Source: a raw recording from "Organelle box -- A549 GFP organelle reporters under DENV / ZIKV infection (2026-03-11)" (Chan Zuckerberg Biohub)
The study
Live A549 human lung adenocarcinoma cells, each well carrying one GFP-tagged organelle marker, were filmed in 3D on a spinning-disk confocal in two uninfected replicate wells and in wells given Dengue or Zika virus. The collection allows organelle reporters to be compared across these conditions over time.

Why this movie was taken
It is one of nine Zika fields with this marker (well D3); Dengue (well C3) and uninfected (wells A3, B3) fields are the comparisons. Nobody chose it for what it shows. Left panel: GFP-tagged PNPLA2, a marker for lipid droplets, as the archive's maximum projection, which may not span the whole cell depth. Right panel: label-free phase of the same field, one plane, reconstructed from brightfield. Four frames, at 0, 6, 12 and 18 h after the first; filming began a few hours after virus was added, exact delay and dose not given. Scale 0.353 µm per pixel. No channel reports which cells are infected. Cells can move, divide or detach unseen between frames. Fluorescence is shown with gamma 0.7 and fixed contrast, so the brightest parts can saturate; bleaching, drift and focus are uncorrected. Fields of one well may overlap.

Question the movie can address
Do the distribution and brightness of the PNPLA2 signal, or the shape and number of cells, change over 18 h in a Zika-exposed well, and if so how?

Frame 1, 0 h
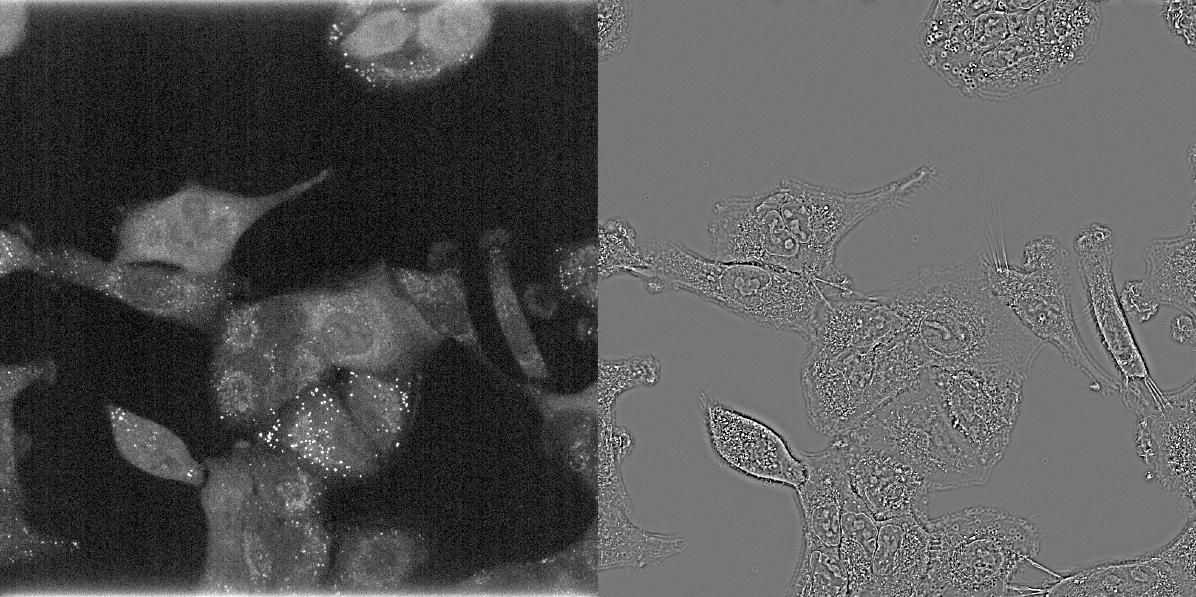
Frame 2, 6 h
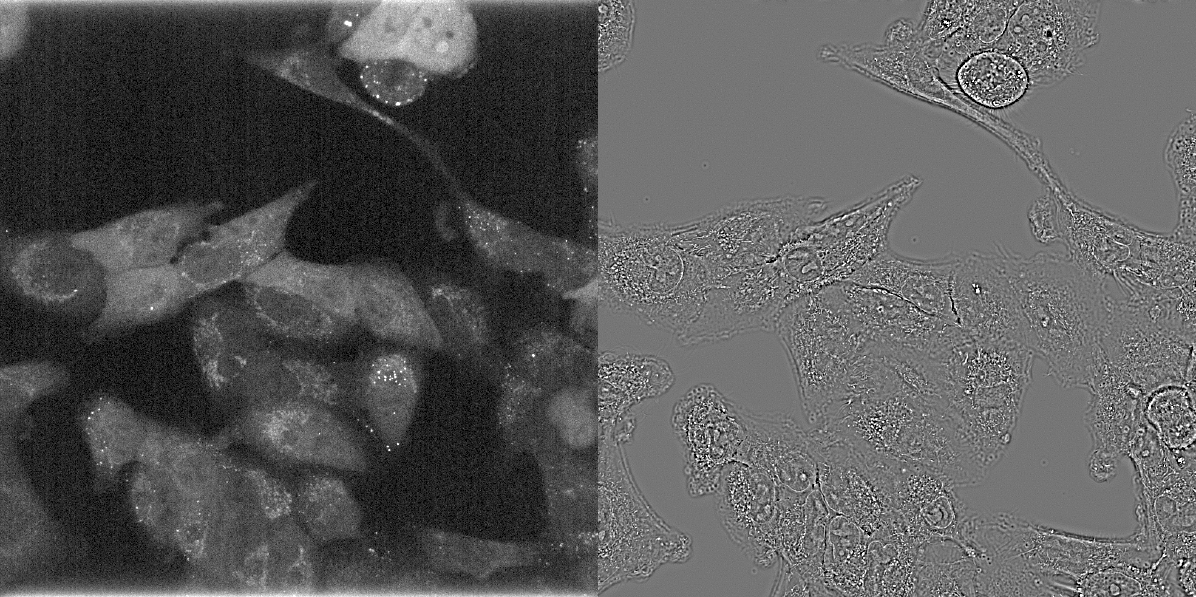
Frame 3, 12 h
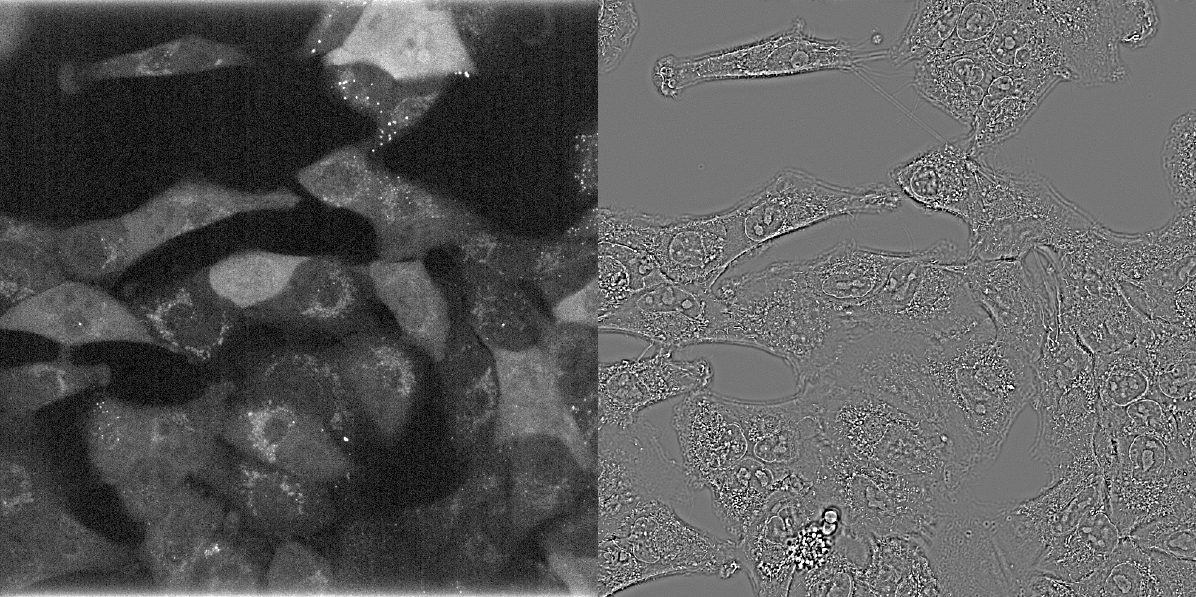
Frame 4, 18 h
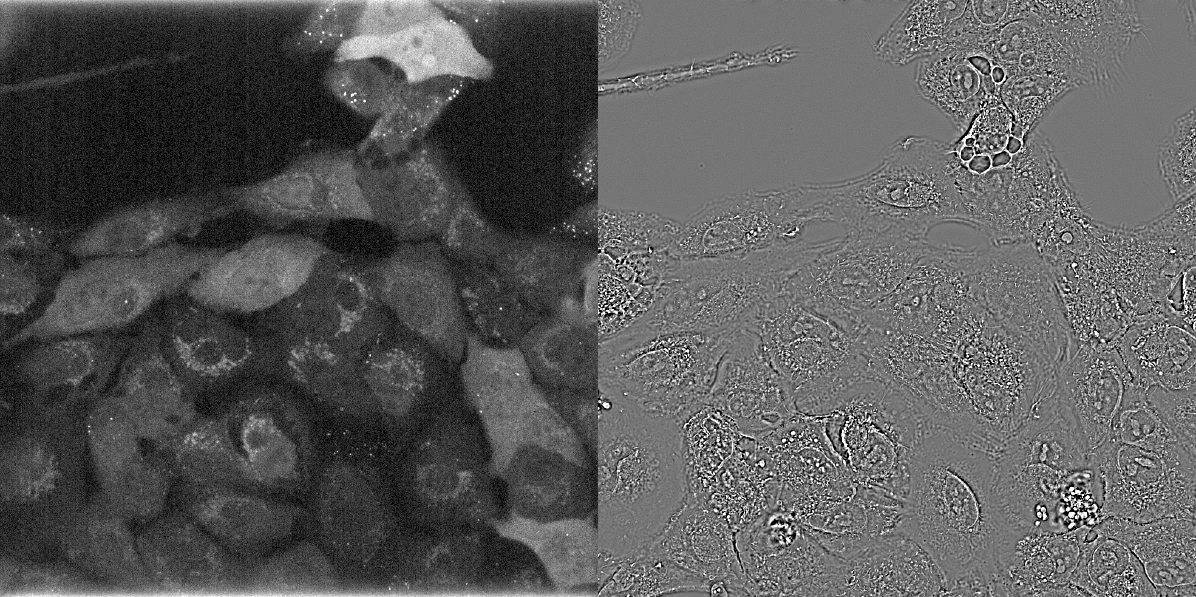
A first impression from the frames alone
Grainy PNPLA2 strands curve around a rounded juxtanuclear zone, not the nucleus. The frames show grainy, thread-like signal curving around a granular zone about 10 µm wide. The zone lacks nucleoli, and the nucleus sits beside it, flattened against it in one cell. The pattern is clearest at 12 and 18 h. Per the earlier notes, clear rings in the uninfected cells examined surrounded a nucleus. From other work, flavivirus replication compartments collect beside the nucleus and push ER into a crescent (PMC7708840) and crowd mitochondria (PMC5915449). By inference, the lipase reporter or autofluorescence may outline such a compartment without any viral label. A large Golgi-centrosome area remains a live alternative.

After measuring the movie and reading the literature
Grainy lipase-reporter rings beside dented nuclei after Zika
In four cells of one Zika-exposed field, grainy fluorescence surrounds a clear round patch beside the nucleus, which looks like the known compartment where Zika copies itself, but no viral stain was used and an untreated cell occasionally shows a smaller ring.

The causal test is missing: there is no dsRNA, viral, ER, Golgi or mitochondrial stain, so neither infection nor the nature of the zone can be shown here.

What is seen is solid. In four cells of the Zika field, at 12-18 h, a grainy GFP ring or horseshoe surrounds a round zone that is not the nucleus. A nucleus lies alongside, clearly flattened or concave in two of the four. Holes are 6.4-9.2 µm wide, and ring signal is 1.8-2.1 times the hole signal, covering 75-100% of directions. Around each hole the GFP follows single-plane phase granules: the true alignment beats every rotation in five of six rings and 32 of 35 in the sixth. The grains are therefore real structures and not made by projection, although a maximum projection hides whether they form a shell or a torus. Contrary to the first reader, the zone is mostly granule-poor and the granules form its rim. At 6 h only notched clusters or partial arcs are present.

Is it tied to virus? Among shuffled ring-detector crops at 12-18 h, strict calls were 8 of 40 in Zika, 1 of 20 in Dengue and 0 of 60 in uninfected fields. One small ring appeared in an uninfected cell at 0 h. Whole-field tiles at 18 h gave 2 of 8, 1 of 4 and 0 of 12; virus against uninfected is then not significant. The raw detector score does not separate conditions, blinding was partial, and each virus has one well. Enrichment is suggestive only, for two Zika fields, one Dengue field and three uninfected fields.

The best explanation, at about 70%, is a flavivirus replication compartment. The nearest paper opened, PMC8699624, describes a toroidal Zika viroplasm beside a bean-shaped nucleus, maturing between 12 and 24 h. In A549, replication vesicles gather on one side of the nucleus in a vimentin cage, and mitochondria condense with them after West Nile virus infection (PMC13288479). By inference, crowded organelles at the rim carry faint reporter or autofluorescence and so outline the compartment. In PMC7708840 the bright ER crescent is itself the dsRNA-rich site, so the clear hole might be the core of a torus holding Golgi and centrosome.

The main rival is a large Golgi-centrosome area, which probably accounts for the weak uninfected rings. No paper accompanies the data. What is left as new is narrow: the known form seen in live A549 with a lipase reporter and phase. Whether PNPLA2 is recruited to the rim cannot be judged.

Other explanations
1. Ordinary or enlarged Golgi-centrosome area that keeps granules out (about 22%). For: small or irregular rings in uninfected cells at U2_7 f1 (75,295) and U1_8 f4 (208,101); tile test not significant. Against: 0 of 60 strict uninfected crops at 12-18 h. Also not exclusive, since Golgi and centrosome associate with the viroplasm (PMC8699624).
2. General stress aggresome or crowding (about 6%). For: aggresomes also sit at the centrosome, and dying cells are present. Against: 0 strict rings in late uninfected frames, some of them crowded. In A549 the viral cluster is itself aggresome-like (PMC13288479), so this overlaps with the main explanation.
3. Nucleus, nuclear lobe, vacuole or gap between cells (<2%). Against: a nucleus with nucleoli lies beside the hole in clear cases; GFP in the hole is at about cytosol level, not background. Such nuclear rings and gaps occur elsewhere and were not counted.
4. Maximum projection, display or focus artefact (<1%). Projection could flatten grains at different heights into an apparent ring and could fill or hide part of a hole, so the 3D shape (shell or torus) is unknown. It cannot by itself make the ring match granules in a single phase plane. A few bright points reach grey level 255 in two of the six ring areas; this does not create the rings.
Grain identity (mitochondria, lysosomes, droplets, ER, autofluorescence) is undetermined.

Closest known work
Nearest: PMC8699624 (opened). Zika forms a toroidal viroplasm beside a concave 'bean-like' nucleus in fixed SNB19 cells; mature form in 23% of infected cells at 12 h and 79% at 24 h; DENV-2 also, seemingly slower. Same: shape, place, dent, timing. Differs: ER and viral stains, fixed, other cell type, no PNPLA2. What is left as new here is only the view in live A549 by PNPLA2 reporter and phase.
PMC13288479 (opened): WNV/ZIKV in A549; one-sided replication vesicles, vimentin cage by 30 h, mitochondria condensed with them (WNV panel). Differs: fixed stains; mitochondria described as co-localised, not as a ring.
PMC10754076 (opened): live ER gathering into perinuclear compartments of 50-300 µm². Our holes, about 32-66 µm² if round, only partly reach that range.
PMC13517270 (opened): toroidal compartments consistent with MR766 but not PRVABC59 or yellow fever vaccine strain in SNB-19; the strain used here is not given.
PMC7708840 (opened): bright ER crescent around a dimmer zone; the Discussion assigns dsRNA and NS2B/NS4B to the dense crescent itself.
PMC5915449 (opened): mitochondria aggregate close to Zika factories in Vero 76; no such factories seen with DENV-2, unlike the one Dengue cell here.
PMC11166935 (abstract only): label-free organelle remodelling with SARS-CoV-2.

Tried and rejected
Against the reading: (a) the automatic ring score does not separate conditions. Counts above 0.25 at f3 and f4 were 12 and 11 (main), 6 and 5 (ZIKV1), 2 and 3 (DENV), 3 and 3 (U1_8), 10 and 2 (U2_7), 1 and 0 (U1_5), so the enrichment rests on my reading of crops. (b) The tile comparison, 3/12 against 0/12, is not significant. It missed one main-movie ring lying at a tile border; a few doubtful tile cases (including T1, main; T13, ZIKV1; T19, U1_8) were not counted. (c) Weak uninfected examples exist. (d) Crop Fisher p 0.0004 for Zika against uninfected treats repeated cells from one well as independent and is descriptive only; Dengue alone p 0.25. (e) In the Dengue ring the GFP-phase match is weakest (r 0.40).
Two earlier detectors mostly caught gaps between cells. A first shuffled pass gave main 8 (2 hand-added), ZIKV1 2, DENV 1, uninfected 1. The third detector recovers all six known rings (0.24-0.42). I had seen several fields before scoring, so blinding was partial. Cells were not counted per field, so no per-cell rate is claimed.

